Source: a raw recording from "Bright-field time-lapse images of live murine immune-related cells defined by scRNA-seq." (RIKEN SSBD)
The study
The depositors filmed single live mouse cells in bright field, then isolated each with an automated cell picker and assigned its type by single-cell RNA sequencing. One set covers three cell lines (T cell, leukemia, hematopoietic progenitor); another covers primary blood CD4+ T, CD8+ T and B cells.

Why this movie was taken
It is one of many recordings pairing a cell's appearance over time with its sequenced type, and was not chosen for a particular event. This cell was typed as hematopoietic progenitor line; the lines were apparently imaged as a mixture (inferred from the file name). No treatment, stimulus or control is recorded; medium, temperature and substrate are unknown. Greyscale transmitted light, Nikon Ti2-E, 20x objective, one focal plane, no reporter: brightness is optical contrast and depends on focus. 30 frames, 1 min apart, 0 to 29 min, none dropped or averaged. The 32 x 32 µm crop was enlarged 4x (0.08 µm per pixel as shown), so fine detail is limited. It appears re-centred on the cell in each frame, so travel cannot be read and neighbours may shift with the crop. Any other cell in view is of unknown type.

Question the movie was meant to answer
What do the outline, size and internal texture of this cell look like over 29 min, and do they change?

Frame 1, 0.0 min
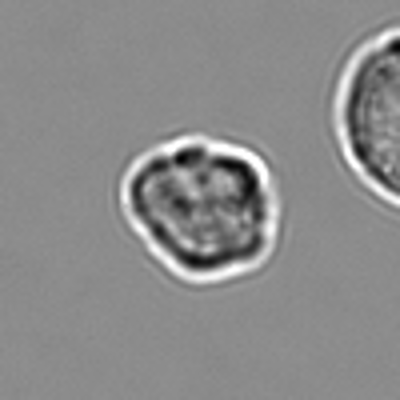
The subject is a single mouse hematopoietic progenitor-line cell, a blood precursor type that normally grows unattached or loosely attached. In such cells a large nucleus typically fills much of the volume, surrounded by a thin layer of cytoplasm with mitochondria and vesicles. Beneath the membrane, an actin-myosin cortex pulls inward against internal pressure. An even balance rounds the cell up, while local weakening of the cortex or new actin polymerization pushes out blebs or ruffles. With no stimulus recorded, the movie tests how much this cell reshapes itself unprompted over half an hour, to pair its appearance with its sequenced identity.

The cell now is compact, about 10 to 11 µm across, but not a relaxed sphere: its outline has blunt corners, flattened sides and shallow indentations, so tension or protrusion is probably uneven around the cortex. A small dense knob at one edge could be a short protrusion, a membrane fold or a bound particle. The continuous, sharply refracting margin suggests an intact membrane, though no viability dye confirms this. The interior is coarse and patchy, probably from organelles and nuclear relief, but the nuclear boundary cannot be resolved. The neighbour, of unknown type, is larger and smoother in outline, and the two are not touching.

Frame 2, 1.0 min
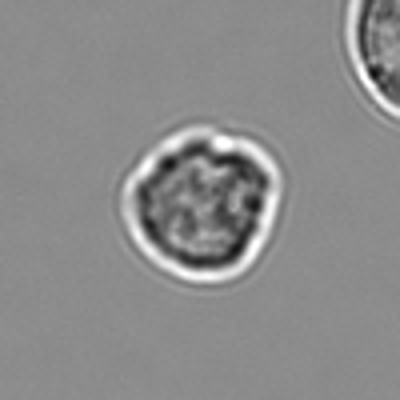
The progenitor cell has evened out its outline within a minute: the flattened lower flank now bows outward and the lower corner has rounded off, while its overall width is nearly unchanged. Probably the actin-myosin cortex relaxed or redistributed its tension, letting internal pressure fill out the flattened sides without much change in volume.

Rounding is incomplete. Where the dense knob stood, a low bulge with a fainter dark band now lifts the margin, and roughly 2 µm further round, the margin dips inward around a bright spot. The knob may have broadened into this bulge, with a fold forming on its flank, so a permanently attached particle seems less likely, though a focus shift could also soften a dark feature.

The coarse interior has also rearranged, through moving organelles, rotation of the whole cell, or both. Rotation is plausible because the neighbour now lies several micrometres farther away along the field, which re-centring alone cannot cause: at least one of the two cells moved, by crawling or by passive drift, and a loosely held cell could roll and present a different profile.

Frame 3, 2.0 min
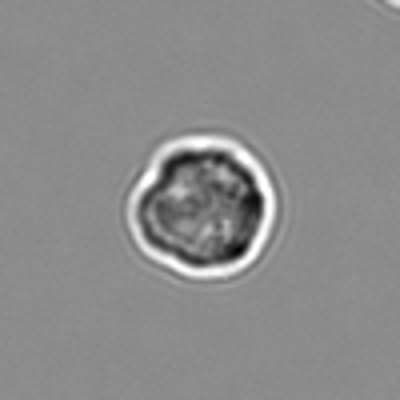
The progenitor cell has not gone on to round up; its surface is still being remodelled. The notch that held the bright spot has largely smoothed out, while a clear indentation now separates a blunt lobe on the left from the upper part of the cell, with a shallower dip below that lobe. Constriction by cortical actin-myosin at the lobe's base, or slow bulging of a weaker cortical patch, would explain this. The lobe is broad and contains textured cytoplasm, unlike a small, clear bleb.

The profile has shrunk in both directions, by roughly 6% in width and slightly more in height, so it covers about a tenth less area. The cell may have drawn in all round and become taller, or rolled or shifted in focus; volume loss cannot be inferred.

Dense material now lies mainly along the flank opposite the lobe, suggesting polarised contents, although rolling could produce the same view. The neighbour is again several micrometres farther away, so relative movement continues, but this does not show which cell moved or that the lobe is a leading edge.

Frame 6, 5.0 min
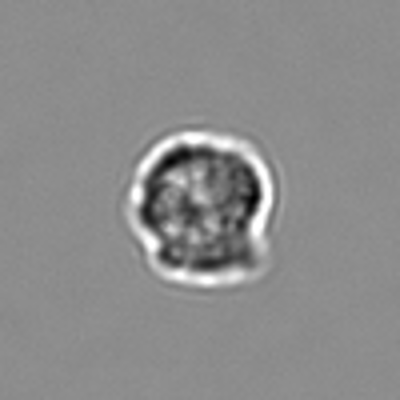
The progenitor cell is reshaping itself in short-lived episodes rather than building one lasting protrusion. The left-hand lobe was gone within a minute, leaving a blunt outline. A small, pale bump then appeared at the lower end, and by now a broad, textured foot spans that end, set off from the rounded body by an indentation on each side.

The pale bump could have been a bleb, where membrane bulges over a weak or detached patch of cortex. Cytoplasm, pushed by cortical contraction elsewhere, may then have filled and widened it, while actin-myosin tension held the waist. Actin-driven spreading is another possibility: the foot's faint right corner may be a thin protrusion, or merely out of focus. The foot is too small and too recently formed to suggest division.

Dense material did not stay along one flank, which weakens the earlier suggestion of polarised contents. Rolling may still contribute to these changing profiles, and the neighbour's absence again shows only relative movement.

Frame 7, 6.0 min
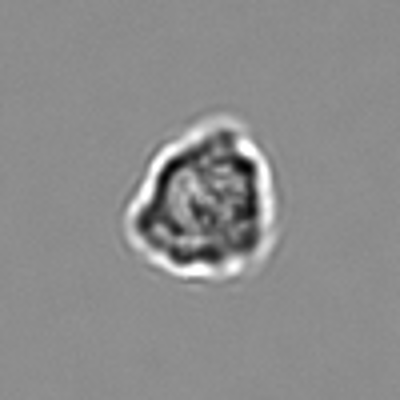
The progenitor cell has dismantled the waisted foot within a minute and now bulges at three places: a small blunt tip at the upper end, a rounded lobe at the lower left and a low swelling at the lower right. The two lower bulges could be what remains of the foot after its waist relaxed and the cell body settled into it, whereas the upper tip rises where the margin was smoothly domed.

The flanks between the bulges have straightened, probably because the cortex is taut there and cytoplasm is being pushed out at weaker patches. The upper tip already holds grey, textured material, so it is either a bleb that has filled or a small actin-driven protrusion; its faint edge suggests it is thin or out of focus.

Rolling may have helped rearrange the interior, but rolling alone would not easily turn a round, footed cell into this three-cornered one. Bulges at separate sites argue against a stable front and rear so far.

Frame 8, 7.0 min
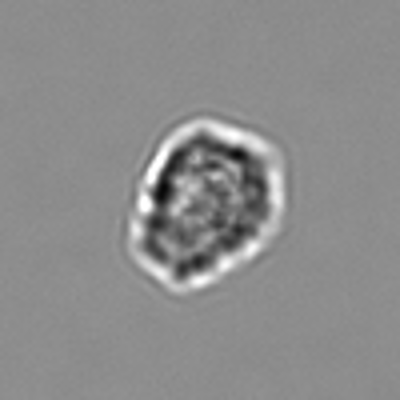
The progenitor cell has drawn in its upper tip and filled out the flanks that were taut a minute ago, turning the three-cornered body into a longer, blunt-cornered one that runs diagonally from the lower left to the upper right. The tip has been absorbed into an obtuse corner, the lower-right swelling has given way to a nearly straight flank, and the upper-right side now bulges outward with grey, textured cytoplasm. The long axis has grown by nearly a tenth with almost no change across it. Probably the cortex contracted or reassembled beneath the old bulges while yielding at the upper right and lower end, so cytoplasm was redistributed between them.

The lower-left lobe seems to persist but is broader, with only a small notch at its upper edge where the flank had curved inward, so not every bulge collapses within a minute.

The coarse interior keeps much of its pattern with at most a slight turn, so here the outline was reshaped around contents that largely held their place, and rolling explains little of it. The profile covers somewhat more area and its dark rim is weaker and more broken, which fits slight flattening, although a focus shift could contribute; swelling cannot be inferred. Curved lines inside the upper-right bulge might mark the nuclear edge or a former cortical boundary, but neither is resolved.

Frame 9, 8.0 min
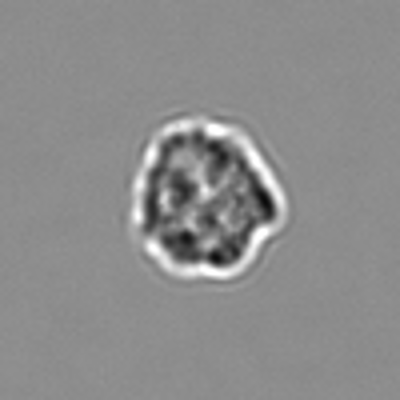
The progenitor cell has pulled in its lower-left lobe and smoothed its upper end, while a blunt corner now projects from its right flank above a distinct new notch. The lobe that seemed to persist a minute ago therefore lasted only a little longer than the others. Probably the cortex contracted around the lower end, shortening the long axis by about a tenth while the cell broadened across it, and tightened locally at the notch. The upper-right flank, which bulged before, is now nearly straight and ends in the corner.

The corner contains dense material up to its edge, so it is more likely a cytoplasm-filled bulge than a clear, fresh bleb. A shallow dent also divides the lower margin, but this does not amount to a division furrow.

The curved internal lines have given way to coarse patches, so they give no support for a stable nuclear boundary. Rolling or a focus shift could contribute, but the profile's area hardly changed, so contents were mainly redistributed.

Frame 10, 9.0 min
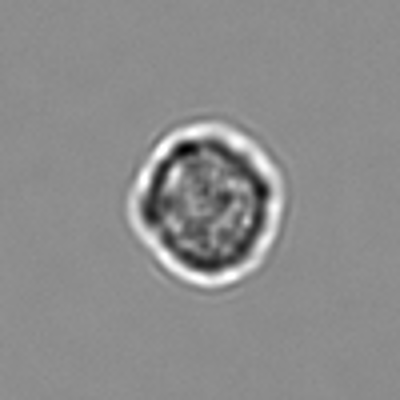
The progenitor cell has rounded up again, to about the same degree as at 2 min but without the clear indentation it had then, drawing in the right-hand corner, opening out the notch beneath it and erasing the dent in its lower margin. Probably the actin-myosin cortex recovered a more even tension around the cell, so internal pressure pushed the indented parts out while the corner was pulled in. The dent's loss within a minute supports reading it as a passing fold rather than a furrow.

Rounding is still imperfect: a blunt corner remains on the left above a shallow dip, and the upper-right flank is slightly flattened. The overall span barely changed, so the contents were mainly redistributed.

A nearly continuous dense band now lines the margin around a finer, greyer interior. A taller, steeper-sided cell would refract this way, but a focus shift could too, so the band is not the cortex itself. The greyer central area might be nucleus, though no boundary is resolved.

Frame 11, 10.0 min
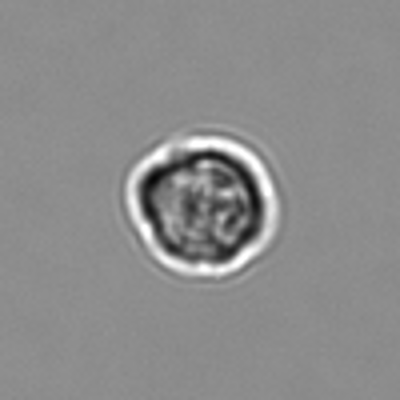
The progenitor cell has shortened along its long axis by roughly an eighth while keeping its width, so its profile is more compact but no longer evenly rounded. Probably the actin-myosin cortex contracted across the upper and lower ends and the cell became taller, which the stronger, more continuous refraction at its margin would fit. A slightly elongated cell rolling toward an end-on view, or a focus shift, could look similar, so volume loss cannot be inferred.

The upper-right flank has filled out into a smooth arc, whereas a broad shoulder now bulges at the upper left and a shallow dent has formed at the lower right. The even tension suggested a minute ago was therefore brief. In the dip beside the shoulder, a small grey spot interrupts the rim and reaches faintly beyond it; this may be a tiny bleb, a thin protrusion or a membrane fold.

The interior has rearranged again, and a loop around a dense spot at the lower right might be a vesicle, though it is barely resolved.

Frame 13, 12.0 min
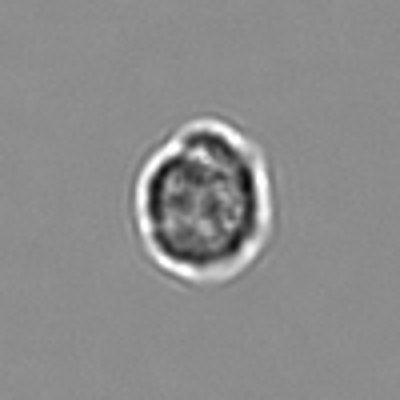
The progenitor cell has elongated toward a newly capped end, going from slightly wider than tall to about one-fifth longer than wide. A lobe first rose where the small grey spot had interrupted the rim, suggesting that the spot was an early bulge, while the neighbouring upper-left shoulder was absorbed. Within the next minute, the notch beside this lobe closed and a single rounded cap formed, as the flanks drew in by roughly a sixth. Probably the cortex contracted around the sides and pushed cytoplasm into a weaker end, although rolling could expose a longer profile.

A dense outer edge and grey material show that the cap is not an empty bleb. The bright patch at its base, already present beneath the earlier lobe, could be a vesicle, a pale cytoplasmic pocket or a refracting fold.

At the opposite end, a pale crescent lies outside the dense band. It may be a shallow clear bleb or a thin, defocused margin. One cap does not yet establish a lasting front.

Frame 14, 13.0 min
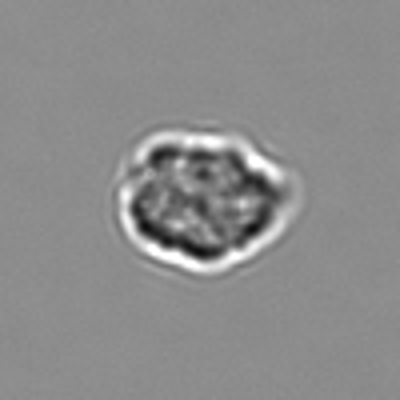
The progenitor cell has swapped its axes within a minute: the formerly capped end is now flat, the sides have reached outward, and the cell is at least a quarter wider than tall. Either cortical tension relaxed along the flanks and rose across the two ends, driving cytoplasm sideways, or the cell made an in-plane quarter-turn and stretched further. The turn is a serious alternative: the previous outline, turned clockwise, resembles the new one, and a bright spot lies behind the right end, where the cap and its basal patch would then be. The interior matches only weakly, so the two cannot be separated. A turn alone would not make the long axis a tenth or more longer. The larger profile would fit some flattening, not necessarily swelling.

The right end tapers to a dense corner with a faint, pale fringe beyond it, perhaps a thin protrusion, a shallow bleb or a defocused edge. On the left, a cleft holds a small grey spot that interrupts the rim, resembling the one that preceded the earlier lobe. Shallow scallops along the lower margin suggest uneven cortical tension. Whether the cap was lost or was carried round to the right end, it has not kept its rounded shape.

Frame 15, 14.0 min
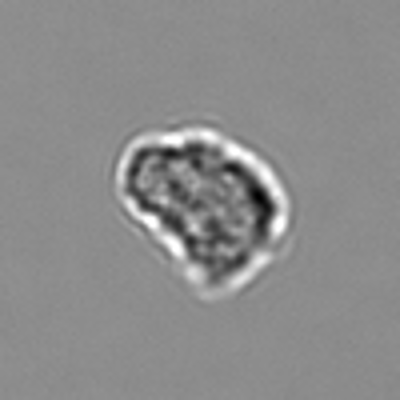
The progenitor cell has bent into an asymmetric, bean-like body whose long axis now runs diagonally, from a rounded lobe at the upper left to a broad, blunt end at the bottom. The lower-left flank has gone from convex to straight, even slightly hollow, while the opposite flank has become a smooth arc that absorbs the dense right-hand corner. Probably the cortex contracted along the straight side and yielded elsewhere. The cell may also have turned in plane, but turning alone would not hollow a convex flank.

The cleft on the left has gone and a lobe with a dense margin lies there, so the grey spot may again have preceded a bulge; after a turn, though, this may not be the same patch of surface.

The bottom end holds textured cytoplasm but has a weak, pale edge, suggesting a thin or defocused protrusion. A gap in the dense margin and a shallow notch set it off from the right flank. Its persistence has yet to be shown.

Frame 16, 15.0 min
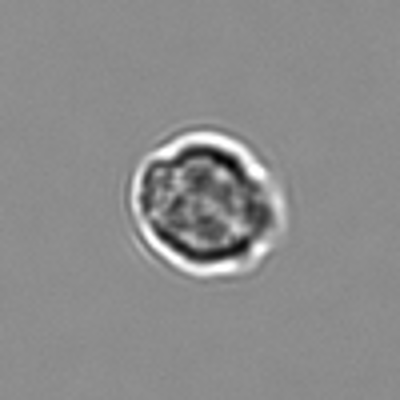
The progenitor cell has pulled in its elongated lower end and returned to a compact, nearly round body, with a broad, low bulge now on its right side. Probably the actin-myosin cortex contracted along the long axis while the hollow lower-left flank yielded, because that flank is now a smooth convex arc. The profile is distinctly smaller and its dense margin thicker along the top and bottom, which would fit a taller cell, although a roll or focus shift could contribute; volume loss cannot be inferred.

The right-hand bulge holds dense, textured cytoplasm behind a weak, pale edge, and the continuous margin breaks at both its shoulders. It may be a cytoplasm-filled bleb or a thin protrusion. It resembles the former bottom end and could be that end turned round, but the upper-left lobe, still set off by a shallow dip, has stayed roughly in place, which makes a simple in-plane turn less likely. The bottom end therefore probably did not persist where it formed.

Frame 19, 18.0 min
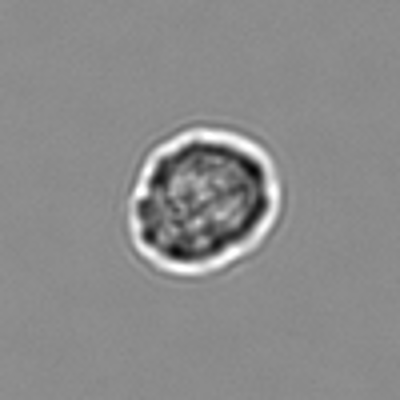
The progenitor cell has retracted its right-hand bulge and continues to make short-lived bulges elsewhere, ending as a compact body with a low lobe at the lower left. Over the first minute the bulge narrowed to a small dense knob with a pale fringe, while a broad cap rose at the upper end. By the next minute the knob had gone, leaving a smooth right flank, and the cap had given way to a blunt, textured tip at the upper right. That tip has now been absorbed too.

The narrowing before disappearance fits a cortex reassembling and contracting around a bleb, although a thin actin-based protrusion could retract similarly. The new lobe lies below a notch where the dense margin is interrupted, so tension is probably still uneven.

Overall size has changed little, suggesting redistribution of contents more than sustained spreading. The finer-textured, rounded central area might be nucleus, but rolling or focus could also expose it.

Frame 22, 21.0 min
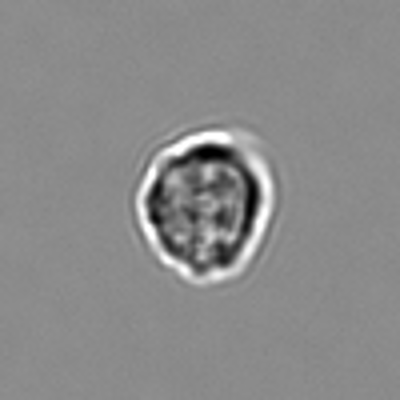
The progenitor cell has pushed out a narrow bulge at the lower edge of its low lower-left lobe, then filled, broadened and largely withdrawn it. After one minute, a blunt tip stood there with a bright pocket inside a thin dense edge. A minute later, darker, textured material occupied the site and a notch marked its right side, while the pale, weak margin ran up much of the lower-left flank to a bright notch. This order fits a bleb that widens and is filled by cytoplasm as the cortex reassembles, although the bright pocket could be a vesicle or refracting fold.

Now only a small dense point remains at the lower end, perhaps the same bulge after retraction or a slight turn. The cell's long axis has swung from diagonal to nearly upright without growing; its area is slightly smaller, so this is reorientation, by cortical reshaping or a turn, more than elongation.

At the upper right, a faint fringe extends beyond a weakened margin, possibly a thin new protrusion or a defocused membrane. Activity near opposite ends again argues against one lasting front. The rounded central area noted earlier is patchy again, so it gives no firm evidence for the nucleus.

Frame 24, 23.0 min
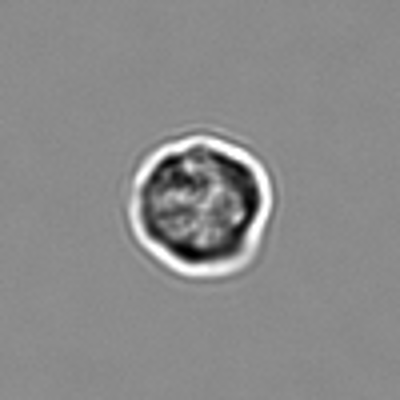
The progenitor cell has rounded its upright body again while making and withdrawing a very small protrusion. Within the first minute the flanks filled out, the dense lower point was absorbed and the faint upper-right fringe disappeared. A small grey knob then stood on the right side, in a gap in the refracting margin. It had gone a minute later, which fits a small bleb or thin actin-based protrusion. It lay some 50° round the margin from the earlier fringe, so it is more likely a separate site than the fringe after a slight turn.

The right side is now closed, with a shallow dent on its lower part, perhaps where the cortex contracted or simply where the surface folds. At the upper end a blunt corner holds grey material that interrupts the dense band, possibly the next weak cortical site. A bright spot lay near that end a minute earlier too, so it may be one vesicle or pale pocket.

The cell is about a tenth shorter and slightly wider than at 21 min, so its contents were probably redistributed. The bar-like internal feature seen at 22 min did not persist and identifies no nuclear boundary.

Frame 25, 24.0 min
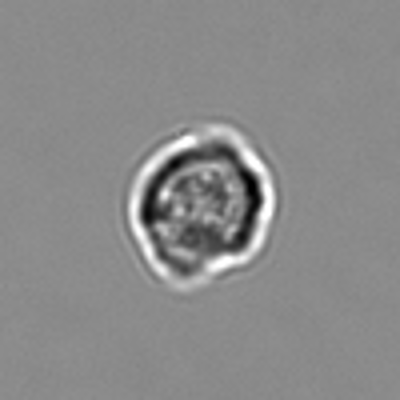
The progenitor cell has pushed out at two opposite ends at once, becoming roughly 15% longer with almost no change in width. At the upper end, the blunt corner that interrupted the dense band has become a broad, low cap with a weakened edge, which supports the suggestion that the cortex was yielding there. A tapered lobe has also formed at the lower left, beside a newly hollowed stretch of margin, while the dent on the right flank has filled out.

Probably cortical tension along the flanks drove cytoplasm into two weaker sites. Both bulges contain grey material, so neither is an empty bleb, though actin-driven protrusion remains possible. The larger profile may reflect flattening or a roll; swelling cannot be inferred.

A pale arc now borders a finely textured, rounded interior, perhaps the nuclear edge. The pale bar at the lower lobe's base might be a vesicle, fold or former cortical boundary. Without a waist, the two-ended shape gives no evidence of division.

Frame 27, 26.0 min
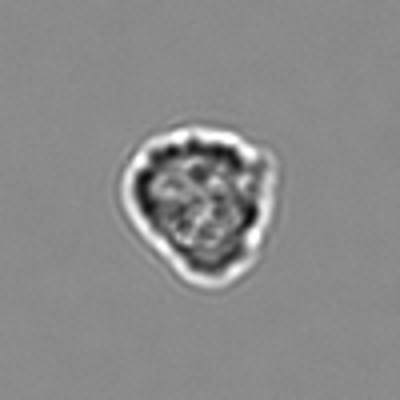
The progenitor cell has pulled in both opposite bulges and then pushed out at new sites, going from a compact, blunt-cornered square to a body that tapers toward its lower end. During the first minute it shortened by about a tenth while its width hardly changed, leaving only a low, weak-edged swelling on the left, so the two-ended shape was another brief episode. That swelling has now merged into a smooth upper-left shoulder, and the lower-left flank has straightened. Probably the cortex contracted along this flank and drove cytoplasm into the lower end and upper-right side.

The upper-right bulge looks most bleb-like: a thin, pale edge encloses grey material beyond a break in the bright margin, whose end overlaps the bulge's base. A thin actin-driven protrusion remains possible. A notch separates the tapered end from the right flank.

The pale arc has broken into coarse patches, weakening its reading as a nuclear edge. The broader profile may reflect flattening or rolling, not necessarily swelling.

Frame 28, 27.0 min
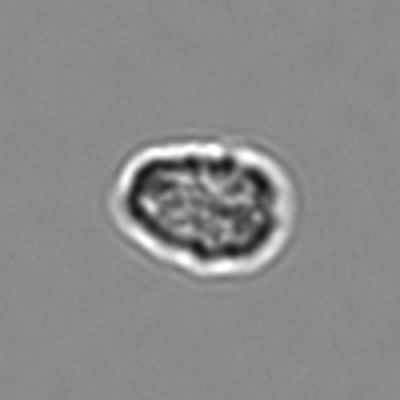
The progenitor cell has swapped its axes again, pulling in the tapered lower end and lengthening sideways: it is nearly a fifth shorter from top to bottom, nearly a fifth wider, and now about 1.4 times as long as broad. Probably the cortex contracted across the upper and lower sides and pushed cytoplasm into both ends, where the bright margin is weakest. With the profile's area roughly unchanged, redistribution is likelier than swelling. An in-plane turn may contribute, but it could not alone produce this greater elongation.

The upper-right bulge has apparently merged into a broad, rounded right end. A break in the upper margin may be the bulge's old base, and the dense band beyond it fits a bleb that widened, filled with cytoplasm and rebuilt its cortex. Pale lines converging beneath the break could mark a former cortical boundary, a fold or vesicles.

A slight kink in the lower margin lies roughly opposite that break, but the two do not form a waist, so there is no evidence of division.

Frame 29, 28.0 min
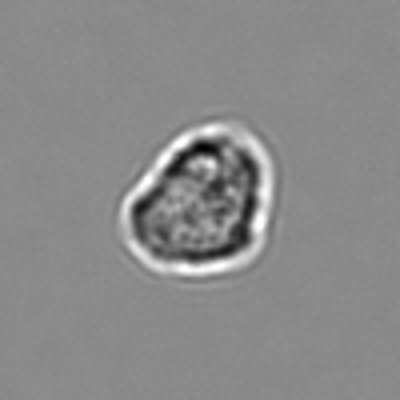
The progenitor cell has probably turned counterclockwise by about 60° while drawing its ends in, so that the sideways body becomes a rounded triangle with its long axis running from the lower left to the upper right. The coarse interior matches its previous pattern far better after such a turn than without one, which is the clearest sign so far that the whole cell, contents included, rotates in plane. Its outline was also reshaped: the ratio of length to breadth fell from about 1.4 to little over 1.2 with only a slight loss of area, probably as cortical contraction at the ends redistributed cytoplasm.

The upper-left flank, straight to slightly hollow, could be the former upper margin and suggests a taut cortex, while the right flank is a smooth arc. At the upper end, near where the weak-edged right end would have been carried, grey material interrupts the dense band behind a paler edge, perhaps a filling bleb or a thin protrusion.

The upper break and lower kink have both gone, further evidence that they were not an early division furrow. A bright, curved pocket near the upper end lies close to where the converging pale lines would be after the turn, so it may be the same fold or vesicle. The finer, greyer interior toward the lower left could include nucleus, but no boundary is resolved.

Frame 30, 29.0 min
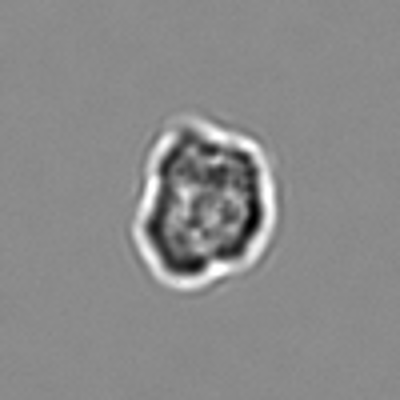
The progenitor cell ends the movie still remodelling: its long axis has swung about a further 30° in the same direction, from diagonal to nearly upright, with almost no change in length or breadth. A continued in-plane turn would explain much of this, although the interior matches nearly as well without one, so cortical reshaping that drew in the lower-left corner may contribute. The left flank is now gently hollow, suggesting a taut cortex there.

At the upper left, a small blunt tip holds grey material behind a faint edge and a break in the bright margin, as in a filling bleb or thin protrusion. The weak site a minute ago lay farther right by about the same angle, so it may be the old site carried round, though a new one is possible. A sharp notch now sets off a dense-edged lobe at the lower end; with no matching indentation opposite, it is not evidence of division.

The curved bright pocket is reduced to a short streak, so it was probably not a stable vesicle in view. Over 29 min the outline and texture kept changing without sustained growth, a lasting front or a resolved nucleus, which fits repeated, shifting cortical activity, with some turning of the whole cell, better than directed polarity.

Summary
This hematopoietic progenitor-line cell reshaped itself throughout the movie. Its actin-myosin cortex probably pulled inward against internal pressure, so contraction in one region pushed cytoplasm toward weaker ones. The bulges could be blebs or actin-driven protrusions. Turning of the whole cell also changed the visible profile, most clearly between 27 and 28 min.

At 0 min the cell was compact but blunt-cornered. A broad foot formed at its lower end by 5 min, gave way to three bulges at 6 min and was followed by a rounder body at 9 min. The cell elongated with a capped end at 12 min, lay sideways and longer at 13 min, by spreading or a quarter-turn, and was compact again at 15 min. Between 18 and 21 min a narrow bulge arose at the edge of a lower-left lobe, filled with textured material, broadened and retracted. The cell was rounded at 23 min, pushed out at two opposite ends at 24 min and stretched sideways at 27 min. It then probably turned by about 60° and ended nearly upright with a small tip and notched lobe at 29 min. Most bulges lasted only one to three minutes, and no lasting front appeared. In other cells, blebs expand in about 10 to 30 s and retract over 1 to 2 min (PMC4632591), so one frame a minute misses most of their growth.

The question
The movie partly answers it. The outline clearly changes, from blunt-cornered (0 min) to angular (7 min), wide and tapered (13 min), nearly round (23 min) and elongated with a notch (29 min). Inside the bright margin, the cell's dimensions vary between roughly 8 and 13 µm and its area between about 67 and 84 µm², without sustained growth; one focal plane cannot give volume. The interior remains coarse and patchy. Its pattern usually rearranges within a minute, but it partly holds from 6 to 7 min while the outline changes, and reappears turned at 28 min. Elsewhere organelle movement, rolling and focus cannot be separated, and no nucleus is resolved. Of three other progenitor-line cells in the dataset, two also made short-lived bulges and rounded up again, while one, beside a neighbour, stayed near-round. So the behaviour is not unique to this cell, but so few cells cannot show that it is characteristic of the line.

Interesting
1. A small grey interruption of the rim preceded a lobe at 10 to 12 min, and perhaps at 13 to 14 min. It could mark local cortical weakening. Confidence is low, because rotation obscures whether the site is the same. Imaging membrane and F-actin reporters every few seconds would test whether cortical actin falls there first.

2. The bulge seen from 19 to 21 min held a bright pocket, then textured material, then retracted. This fits a bleb that fills as its cortex reassembles. Confidence is moderate for the sequence and low for the mechanism. Myosin II or Arp2/3 inhibition, with cortical imaging, could separate blebbing from actin-driven protrusion.

3. The interior at 28 min matches that at 27 min after a turn of about 60°, so part of an apparent change of axis was rotation of the whole cell. Fluid drift or shifting contacts could drive it. Confidence is moderate for this interval and low for other turns. Fast three-dimensional imaging with a nuclear or organelle marker would separate turning from reshaping. Compact shapes recur between elongated ones, but their timing is no more regular than chance would give in 30 frames.

